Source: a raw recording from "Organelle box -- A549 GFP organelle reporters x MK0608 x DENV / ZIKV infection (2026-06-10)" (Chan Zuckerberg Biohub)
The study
Live A549 human lung adenocarcinoma cells carry one GFP organelle marker and one mCherry virus reporter, and are imaged every 6 h with or without virus, and with MK-0608 (a chemical inhibitor that blocks viral genome replication) or its solvent DMSO.

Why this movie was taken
It is one field of many in a drug-by-infection collection, not chosen for what it shows. Here cells received dengue virus and 30 uM MK-0608. Top left: GFP-G3BP1, a stress granule marker. Top right: label-free phase, one plane. Bottom left: mCherry pAL40, a DENV infection sensor; from general knowledge, such sensors are anchored in the endoplasmic reticulum and move into the nucleus once cut by the viral protease. Bottom right: merge, GFP green, mCherry magenta. Four frames, at 0, 6, 12 and 18 h after the first; filming began a few hours after virus was added; dose not given. 0.352 µm per pixel. GFP is a maximum projection that may not span the whole cell depth; gamma 0.7, brightest parts can saturate; no bleaching, drift or focus correction. Cells can move, divide or detach unseen between frames. Other movies cover infected DMSO and uninfected wells; fields of one well may overlap.

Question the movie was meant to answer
With dengue virus and MK-0608 present, do the distributions of G3BP1 and of the sensor change over 18 h, in which cells and when?

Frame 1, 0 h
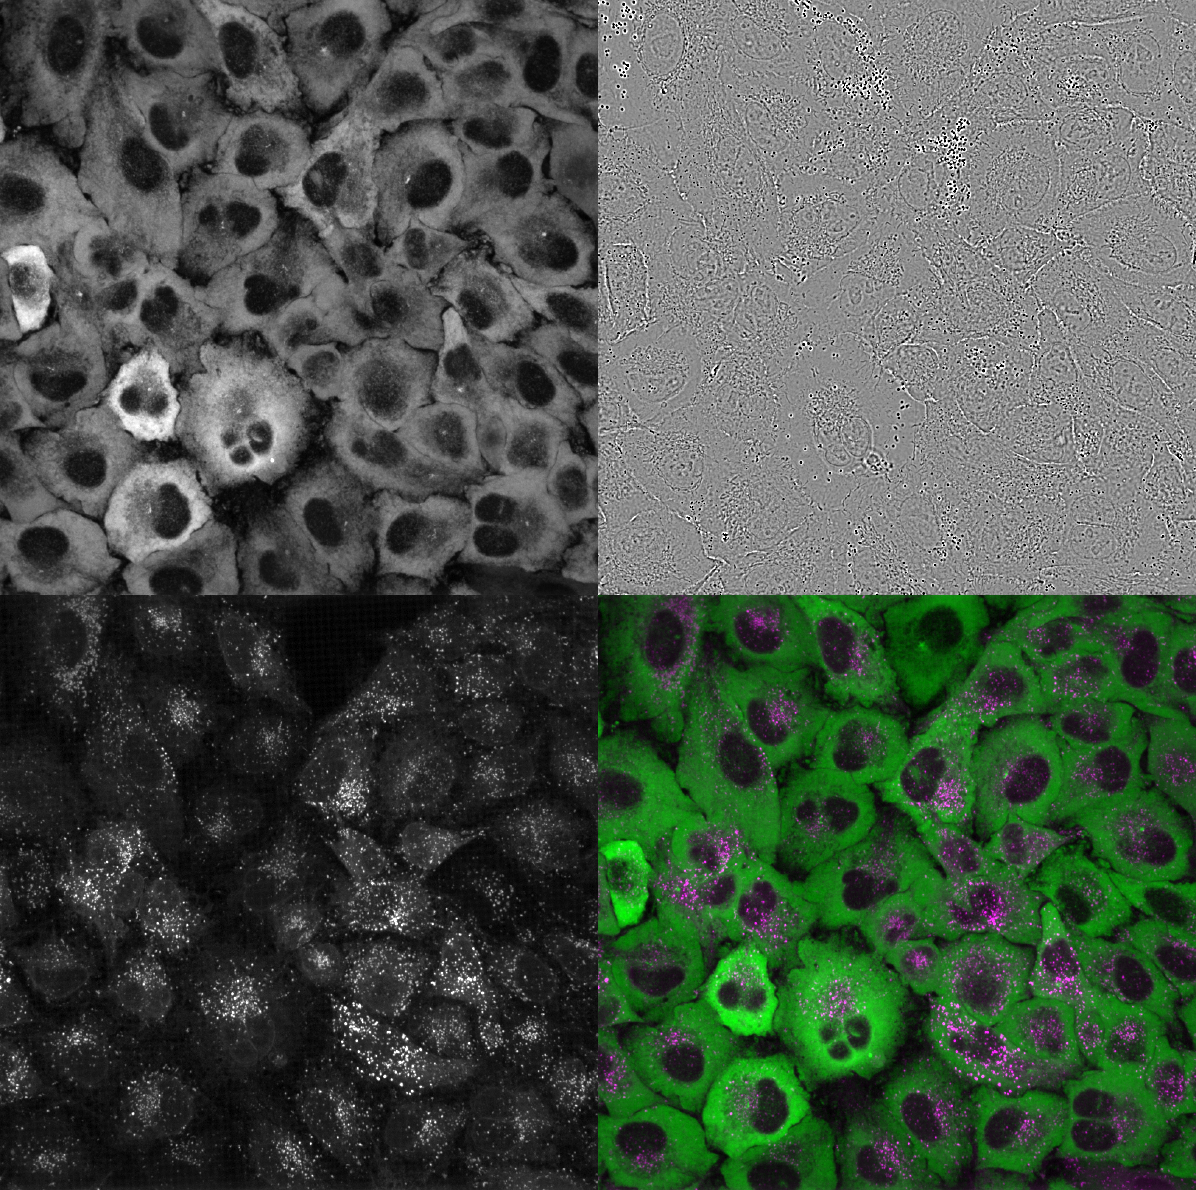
These A549 lung cells form a nearly continuous sheet, and each one is a possible host for dengue virus. G3BP1 is an RNA-binding protein that normally stays dispersed in the cytoplasm; when translation stalls, it condenses with untranslated mRNA into stress granules. Dengue translates its genome at the ER, where the viral NS2B-NS3 protease would cut the sensor and free mCherry to enter the nucleus. MK-0608, known from other work as a nucleoside inhibitor of the viral polymerase, should block genome copying and so keep protease scarce, although incoming genomes can still be translated. The experiment asks whether either reporter redistributes despite the drug.

At present the cells show no clear sign of either response. G3BP1 fills the cytoplasm smoothly and is largely excluded from nuclei, with only sparse tiny specks rather than multiple large granules. A few cells carry much more of it, including a large cell with several nuclei or nuclear lobes, probably reflecting uneven expression or cell thickness. The sensor forms a faint cytoplasmic haze plus bright puncta clustered beside the nuclei, perhaps mCherry accumulating in lysosomes. Most nuclei are about as dim as that haze and about a third are darker; some are outlined by a thin sensor rim, as expected for an anchor in the ER, which is continuous with the nuclear envelope. Uninfected wells start with the same pattern. One cell near the upper edge has almost no sensor, so it could not report infection. Absence of nuclear sensor does not show that cells are uninfected this early.

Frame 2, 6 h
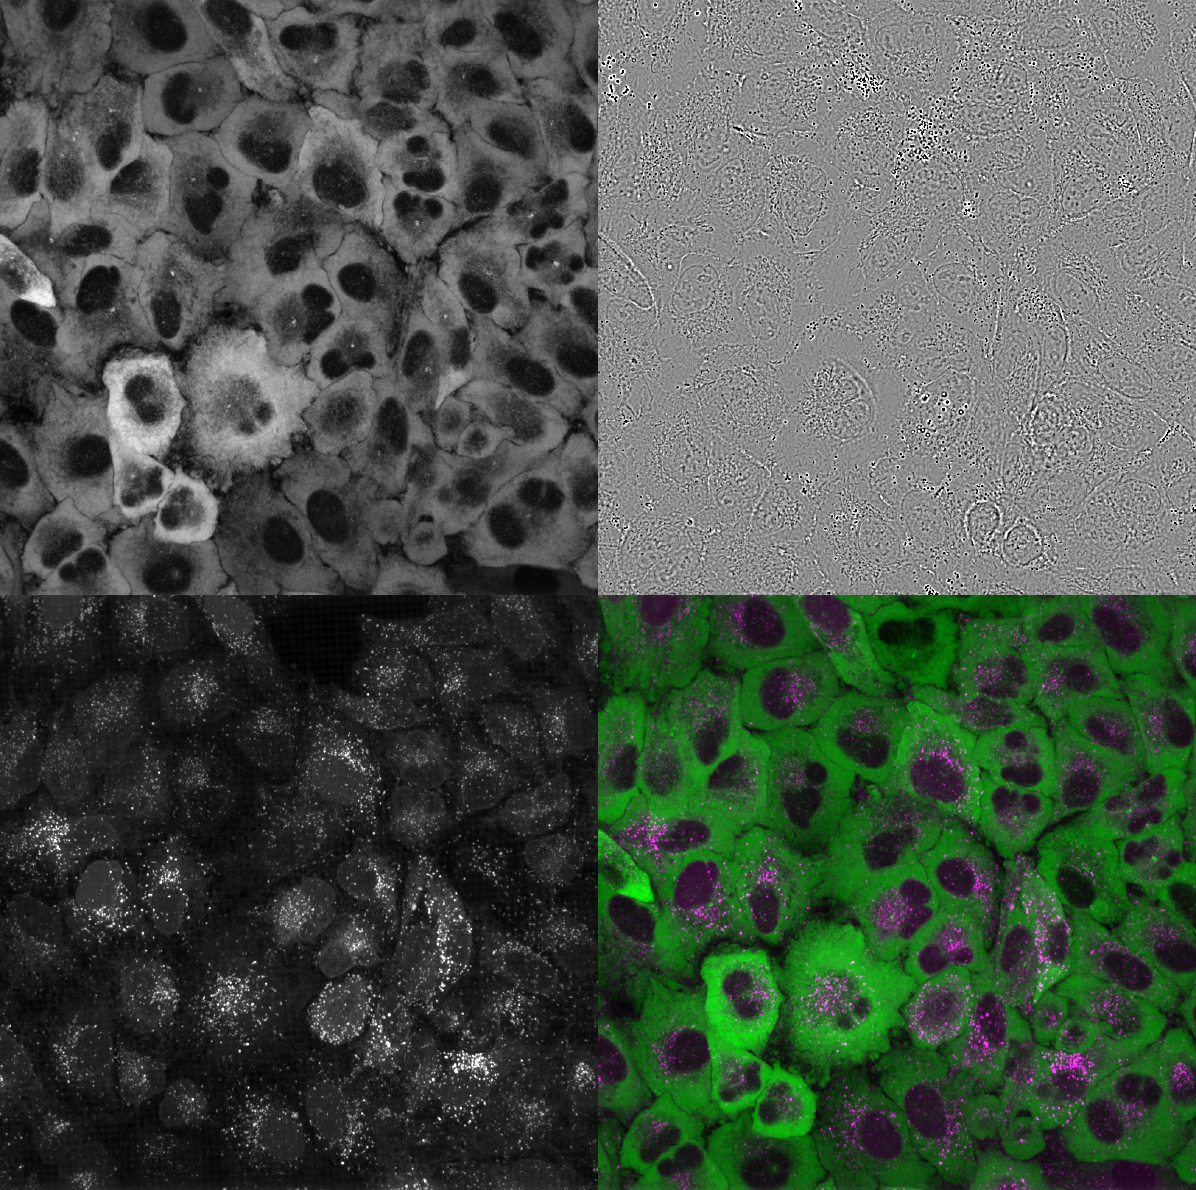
A few cells may be starting to release sensor, but most of the sheet is unchanged. The clearest nuclei, evenly filled rather than rimmed, belong to a G3BP1-smooth cell bordering the sensor-poor cell, one near the left edge and a few near the centre. In that bordering cell nuclear sensor has about doubled since 0 h while its cytoplasmic haze has fallen, which suggests relocation rather than a focus change. Across the sheet, about one nucleus in eight is now at least twice as bright as its cytoplasm, against about one in fifty at 0 h. Uninfected fields hold up to about one in ten such nuclei, so the count alone does not show infection. Early translation of incoming genomes could supply some protease despite MK-0608. An infected field without the drug is further along at this time, with about four nuclei in ten past that level. Most sensor here remains as puncta beside nuclei.

G3BP1 stays dispersed, with only isolated specks, so the cells show no stress granule response, even where sensor has begun to move. The sheet stays viable and active: one G3BP1-rich cell near the large multilobed cell has apparently been replaced by two smaller, rounded, equally bright neighbours, probably its daughters after an unseen division, and a second pair of small rounded cells in the lower sheet also looks newly divided. The sensor-poor cell persists.

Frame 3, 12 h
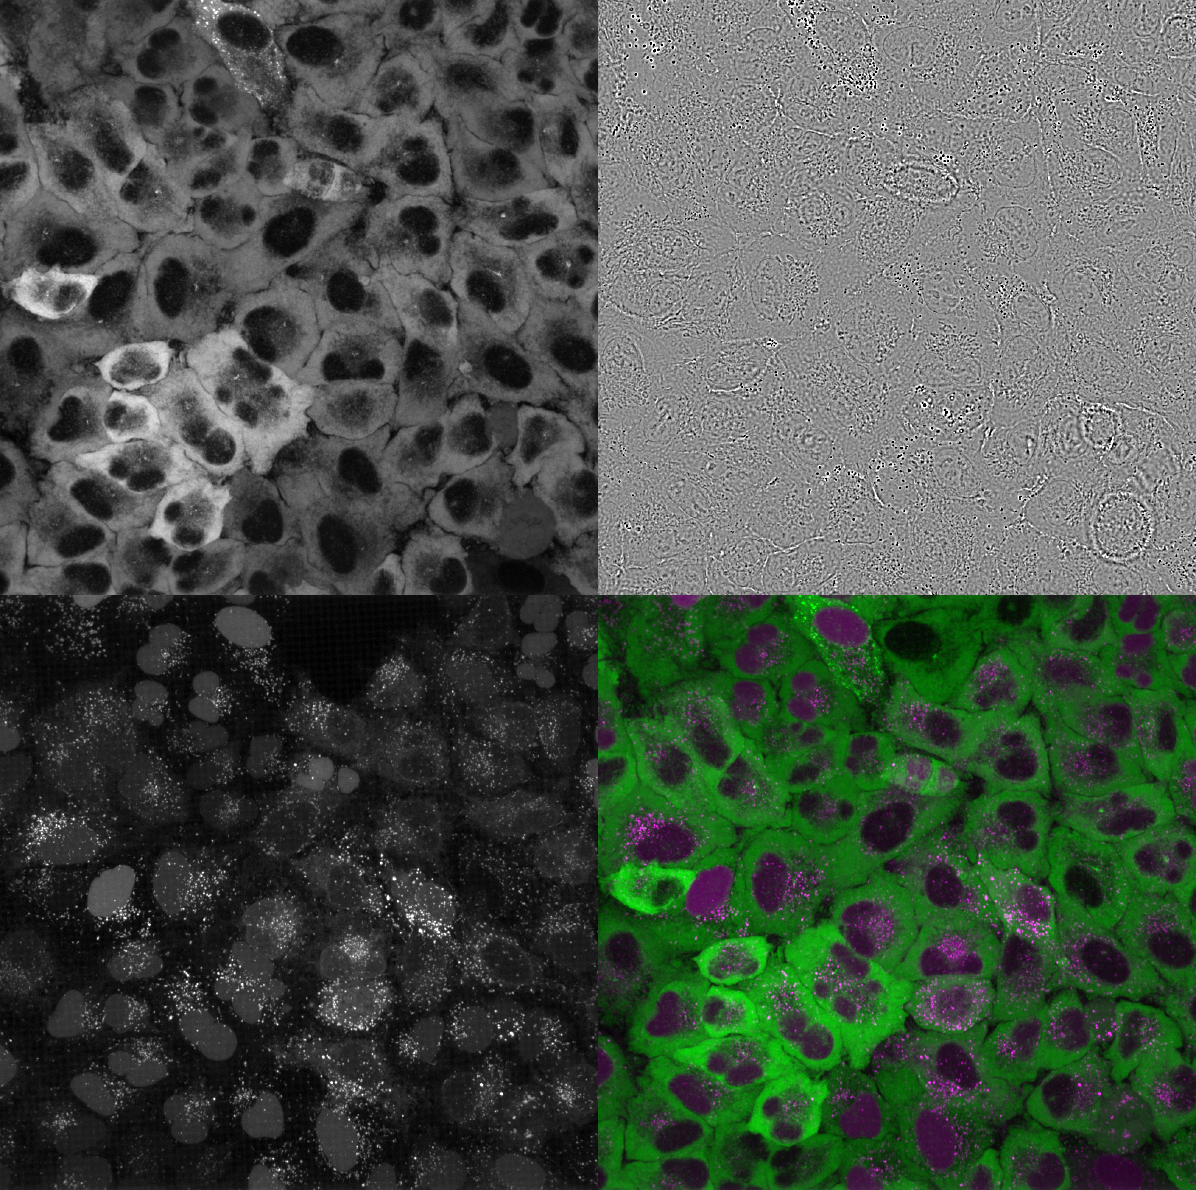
Sensor is now clearly in the nuclei of many cells, filling them evenly over a darker cytoplasm: about four nuclei in ten are at least twice as bright as their cytoplasm. It is strongest in the cell bordering the sensor-poor cell, one near the left edge and a small G3BP1-rich pair above the centre. Many neighbours, especially right of centre, keep dim nuclei, so a focus shift alone is unlikely. Uninfected fields, with or without the drug, stay at about one nucleus in ten or fewer, which argues against spontaneous release or a drug effect. Viral protease is therefore probably cutting the sensor despite MK-0608, through translation of incoming genomes or incomplete block of copying. An infected field without the drug has more filled nuclei and brighter ones at this time, which fits slower release under MK-0608.

The cell bordering the sensor-poor cell also shows the first stress granule response: its G3BP1, smooth at 6 h, has condensed into many cytoplasmic granules. Its nucleus already held sensor at 6 h, so release came first. Translation has probably stalled there, perhaps through viral RNA sensing by PKR. Other cells with sensor-filled nuclei keep G3BP1 dispersed, so sensor release does not reliably bring granules. In Huh7 cells dengue represses host translation while suppressing stress granules [PMC5225315], so dispersed G3BP1 does not prove normal translation. The sheet still proliferates: one rounded cell, with G3BP1 no longer excluded from a nucleus, is probably in mitosis, and the G3BP1-rich pair, divided by a straight border, looks like recent daughters.

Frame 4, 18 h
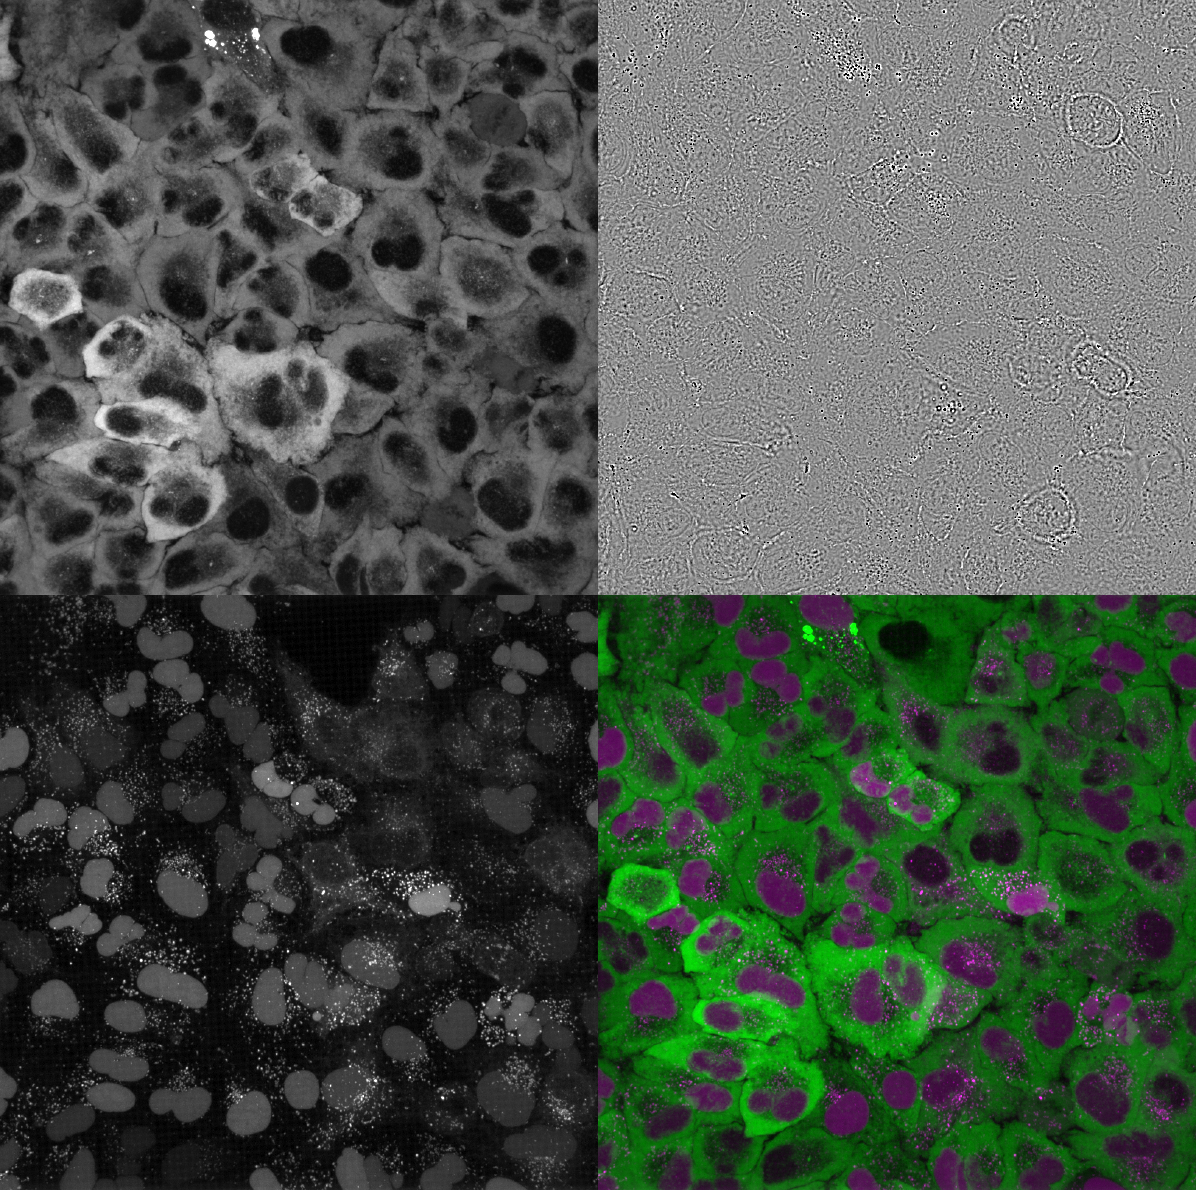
Mobile sensor keeps accumulating. About three nuclei in four are now at least twice as bright as their cytoplasm, including most in the left and lower sheet, while the cytoplasmic haze there has faded, as expected if sensor moves from ER to nucleus. A patch below and beside the sensor-poor cell still has dim nuclei; these cells keep the haze and some show nuclear rims, so they hold sensor that is mostly uncut. The sensor-poor cell remains uninformative. Uninfected fields, with or without MK-0608, show almost no such nuclei, so the rise depends on infection and probably reflects protease. An infected field without the drug has a similar share of filled nuclei, so in this well the drug seems to delay release more than prevent it. What cannot be separated is incomplete drug block from translation of incoming genomes.

In the granule-bearing cell, much of the G3BP1 now sits in two clusters of large, intense bodies, with smaller granules remaining and a dimmer surrounding cytoplasm. The granules have probably fused or coarsened, suggesting a persistent translational arrest, though this cell could also be deteriorating. Its nuclear sensor is no brighter than at 12 h. Elsewhere G3BP1 stays dispersed, even where nuclear sensor is strong, so granules remain rare here, whereas well over ten cells carry them in the infected field without the drug.

Division continues: three rounded cells with evenly spread G3BP1 are probably in mitosis, one of them in the sensor-dim patch. The G3BP1-rich pair already formed by 12 h has flattened into two spread neighbours, both with sensor-filled nuclei.

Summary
These A549 cells supply the ribosomes and ER membrane on which dengue makes its protease. Cleavage should free mCherry to enter nuclei, and stalled translation can condense G3BP1 into stress granules. At 0 h, G3BP1 was dispersed and the sensor was in perinuclear puncta, faint cytoplasmic haze and some nuclear rims, with nuclei mostly no brighter than the haze. Nuclei at least twice as bright as their cytoplasm rose from about 2% at 0 h to 12% at 6 h, 39% at 12 h and 75% at 18 h, while a patch beside the sensor-poor cell stayed dim. Cytoplasmic haze faded where nuclei filled, which fits progressive release of mCherry, probably by viral protease. One cell bordering the sensor-poor cell gained nuclear sensor by 6 h, formed many small G3BP1 granules by 12 h and concentrated much of it in two clusters of large bodies by 18 h. Other cells kept G3BP1 dispersed. The sheet stayed largely intact, and rounded, probably mitotic cells and new pairs show that division continued.

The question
Yes for the sensor, rarely for G3BP1. The sensor redistributes in a few cells at 6 h, when the count barely exceeds uninfected fields, clearly in many at 12 h and in most at 18 h. G3BP1 clearly redistributes in one cell, smooth at 6 h, granular at 12 h and coarsened at 18 h. Uninfected fields, with or without MK-0608, keep such nuclei at 11% or less throughout, so spontaneous release or the drug alone does not explain the rise. An infected DMSO field reaches 42% at 6 h and 57% at 12 h, but 69% at 18 h, and well over ten of its cells then carry granules. Two more fields of the drug-treated well follow the same slower course as this one. MK-0608 therefore seems to delay sensor release by roughly one 6 h frame and to keep granules rare, without preventing release. This rests on one well per condition, with only one field in each comparison well. A related ER-anchored reporter moved to the nucleus from about 8 h after dengue infection, and not in uninfected cells [PMC9640912]. Still open is whether the protease came from incoming genomes or from incomplete block; the same compound (7DMA) has reported EC50 values of about 5 to 15 uM across several flaviviruses [PMC4862633], so some copying at 30 uM is possible.

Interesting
First, sensor-dim cells persist together at 18 h beside the sensor-poor cell. They still hold ER-like sensor haze, so lack of sensor is an unlikely reason; they may have escaped infection or controlled it. The grouping is fairly clear, its cause uncertain. Some dim cells also remain in the infected DMSO field. Staining this field for viral RNA and NS3 would test it.

Second, many cells have lobed or multiple nuclei. Uninfected fields with and without MK-0608 show them too, so neither virus nor drug is needed and the A549 line itself is the likeliest source. A rise over time is not established: the share of irregular nuclear outlines showed no steady increase here. A DNA dye and frequent imaging would show whether failed divisions add to them.

Third, G3BP1-rich cells became a cluster around the large multilobed cell, from a few at 0 h to several by 12 h. They probably inherited high expression, yet showed no clear granules, so abundant G3BP1 alone seems insufficient. I am moderately confident. Lineage tracking, plus arsenite to check that they can form granules, would test both ideas.

